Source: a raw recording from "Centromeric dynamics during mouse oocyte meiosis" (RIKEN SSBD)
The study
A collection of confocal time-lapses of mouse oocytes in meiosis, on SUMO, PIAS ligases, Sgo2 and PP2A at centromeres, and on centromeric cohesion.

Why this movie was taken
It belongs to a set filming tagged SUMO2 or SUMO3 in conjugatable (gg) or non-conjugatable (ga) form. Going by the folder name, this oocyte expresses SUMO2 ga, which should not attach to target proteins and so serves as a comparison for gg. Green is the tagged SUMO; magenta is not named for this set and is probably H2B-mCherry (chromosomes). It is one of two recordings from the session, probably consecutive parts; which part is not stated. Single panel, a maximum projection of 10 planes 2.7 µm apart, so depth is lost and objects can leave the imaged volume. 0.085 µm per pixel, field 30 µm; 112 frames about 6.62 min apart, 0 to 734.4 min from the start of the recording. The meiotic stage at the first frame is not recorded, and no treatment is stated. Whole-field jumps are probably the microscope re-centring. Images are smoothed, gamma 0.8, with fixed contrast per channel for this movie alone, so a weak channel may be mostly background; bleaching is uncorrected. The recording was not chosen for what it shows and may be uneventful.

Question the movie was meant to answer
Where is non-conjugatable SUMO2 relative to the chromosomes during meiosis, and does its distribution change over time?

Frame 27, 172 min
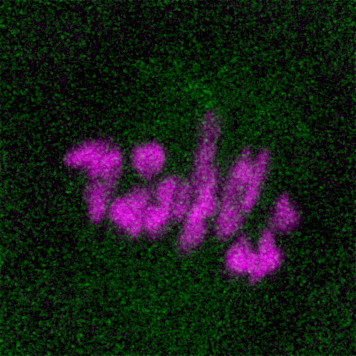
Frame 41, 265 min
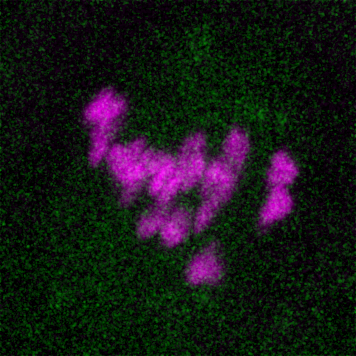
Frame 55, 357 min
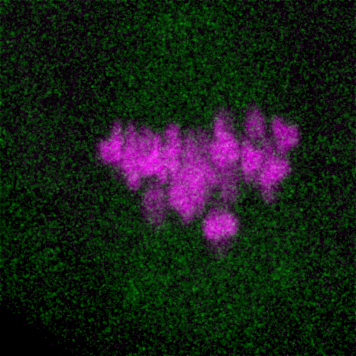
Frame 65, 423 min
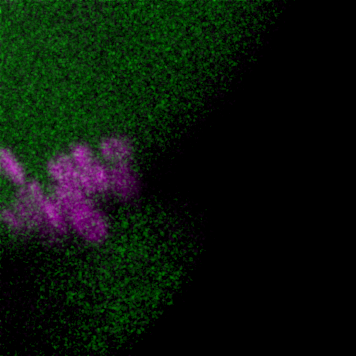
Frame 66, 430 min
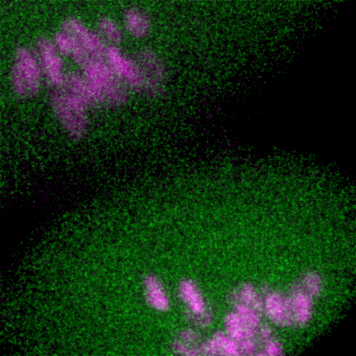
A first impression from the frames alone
Non-conjugatable SUMO2 forms recurring compact foci near the presumed spindle poles. Frames: small SUMO2 ga patches stand above the grain beyond one side of the band from 159-172 min and recur at about 205, 265-311 min. They appear at both ends by about 324 min and turn with the zone until about 410 min. Inference: free exclusion from organelles can explain the broad zone but not compact foci inside it. A protein unable to conjugate could still be held by SUMO-interacting motifs in pole material or in a condensed spindle domain. Aggregates of tagged protein or autofluorescent vesicles gathered at the poles are the plain alternatives.

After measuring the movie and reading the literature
SUMO2 unable to conjugate dots presumed spindle ends
In two of four mouse eggs filmed, a tagged SUMO2 built so that it should not attach to other proteins shows small spots at the ends of the presumed spindle during the first meiotic division, but no test here tells whether pole material holds it, or whether the spots are clumps or glowing vesicles.

No test available here can say what these spots are. The set has no spindle-pole marker, uninjected oocyte or free fluorescent protein, so the cause remains open.

What is seen is solid in two of four SUMO2 ga oocytes. The tagged, supposedly non-conjugatable SUMO2 fills a spindle-shaped zone. In the main movie, 37 small spots stand out in frames 25-63, where 4 are expected from grain; only one appears in frames 1-24. Of the 37, 36 lie in the polar caps. Synthetic spots placed at random and recovered by the same detector are polar 37% of the time. Both ends carry spots, 20 and 16, though both pass threshold together in only 3 of 39 frames. A second oocyte, L4, gives 55 spots against 2.4, 89% polar against 42%.

Several results limit this. L4's spots are mostly at one end (41 to 8) and show no preference for the zone edge (38% against 43%). L3 shows no polar excess although synthetic spots are recovered well, and its nearly round zone suggests a tilted view. L2 shows none either and cannot be judged for the same reason. The conjugatable movies are no control: only 18 of 780 synthetic spots are recovered in L18. So nothing shows that the spots belong to the ga form alone. Early absence holds for spots of the same brightness (170/192 recovered) but less firmly if they scale with background (131/192).

Maximum projection and planes 2.7 µm apart can make spots flicker or overlay depths. They do not readily explain polar clustering or a site followed through nine successive frames.

Pole material is the leading reading, at about 38%. Mouse MTOCs fragment and merge as the poles form, which fits position and timing. But spot brightness stays near 30 units while the surroundings double. That could mean limited sites, or equally clumps or vesicles carried to the poles. L4 also has a slight red excess, 36 of 49 spots, consistent with autofluorescence or bleed-through.

The nearest paper opened places SENP3 near gamma-tubulin and SUMO-2/3 at centromeres; another shows endogenous SUMO-2/3 on chromosomes. I found no report of unconjugated SUMO2 at oocyte poles, but the source paper could not be read. This is a localisation lead, and the mechanism is untested.

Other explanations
1. Aggregates of tagged protein, or vesicles carrying it, gathered at minus ends: about 0.32. For: constant absolute brightness as free signal rises, irregular and unequal clusters, one-end bias in L4. Against: strong polar placement and few early spots, though dynein gathering could give both.
2. Autofluorescent vesicles at the poles: about 0.18. For: brightness independent of free signal; a small but consistent red excess at L4 foci, 0.66±0.18, 36 of 49 positive, which could also be green bleed-through at about 2% of the green excess; no uninjected control. Against: no red excess in the main movie.
3. Locally accessible volume or crowding of soluble protein: about 0.09. For: the broad zone itself. Against: compact foci at 1.4-2.9 times the local ring that do not scale with free pool.
4. Noise or processing artefact: about 0.03. A maximum projection selects bright grain, and 10 planes 2.7 µm apart can make spots flicker, stack unrelated depths or give false co-location at the pole outline. Surrogates, successive-frame tracks and random spike-ins make this unlikely as the whole cause. Averages in a check show the same foci but were not the evidence for detection. Field edges crop some upper-pole foci.

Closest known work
Nearest: PMC4616058 (opened), mouse oocytes. SENP3, which favours SUMO-2/3, closely associates with gamma-tubulin; it states SUMO-1 localises to the spindle and SUMO-2/3 concentrate at centromeres. Same: SUMO machinery near MTOC material. What is left as new: compact foci of a supposedly non-conjugatable SUMO2 at the presumed poles in live meiosis I, seen in 2 of 4 oocytes.
PMC11496499 (opened): endogenous SUMO-2/3 on chromosomes at pre-MI, MI and MII; no pole foci in the passages read. Differs: antibody to endogenous SUMO-2/3. This counts mildly against a strong endogenous pole pool.
PMC4501430 (opened): MTOC fragments regroup into poles in live mouse oocytes; no SUMO in the passages read.
PMC6168266 (opened): aMTOC foci; no SUMO in the passages read.
PMC5222697 (abstract only): C. elegans oocyte ring-complex proteins with functional SUMO-interacting motifs; a precedent for non-covalent recruitment, between chromosomes and not at poles.
Wang 2010 and Yuan 2014 on SUMO-1 in mouse oocytes: seen as citations only, not opened.

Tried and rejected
Inverted-contrast null: replaced, because clipped noise is skewed. Plate-normal polar window: weak for L4, replaced by the zone axis. Random-pixel position null: replaced by recovered spike-ins, same answer. Shuffled surrogates as a position null: rejected, as they keep some focus light and are themselves 73% polar. Claim of absence in conjugatable SUMO: withdrawn, since sensitivity in L18 is 18/780 and L13 is not measurable. Claim of disappearance at anaphase: not established, 39/78 spikes recovered in the main movie and 53/108 in L4. L4's 15 post-anaphase spots may include its bright bridge/midbody and were not interpreted. Tracking by chromosome centroid: lost the top focus.

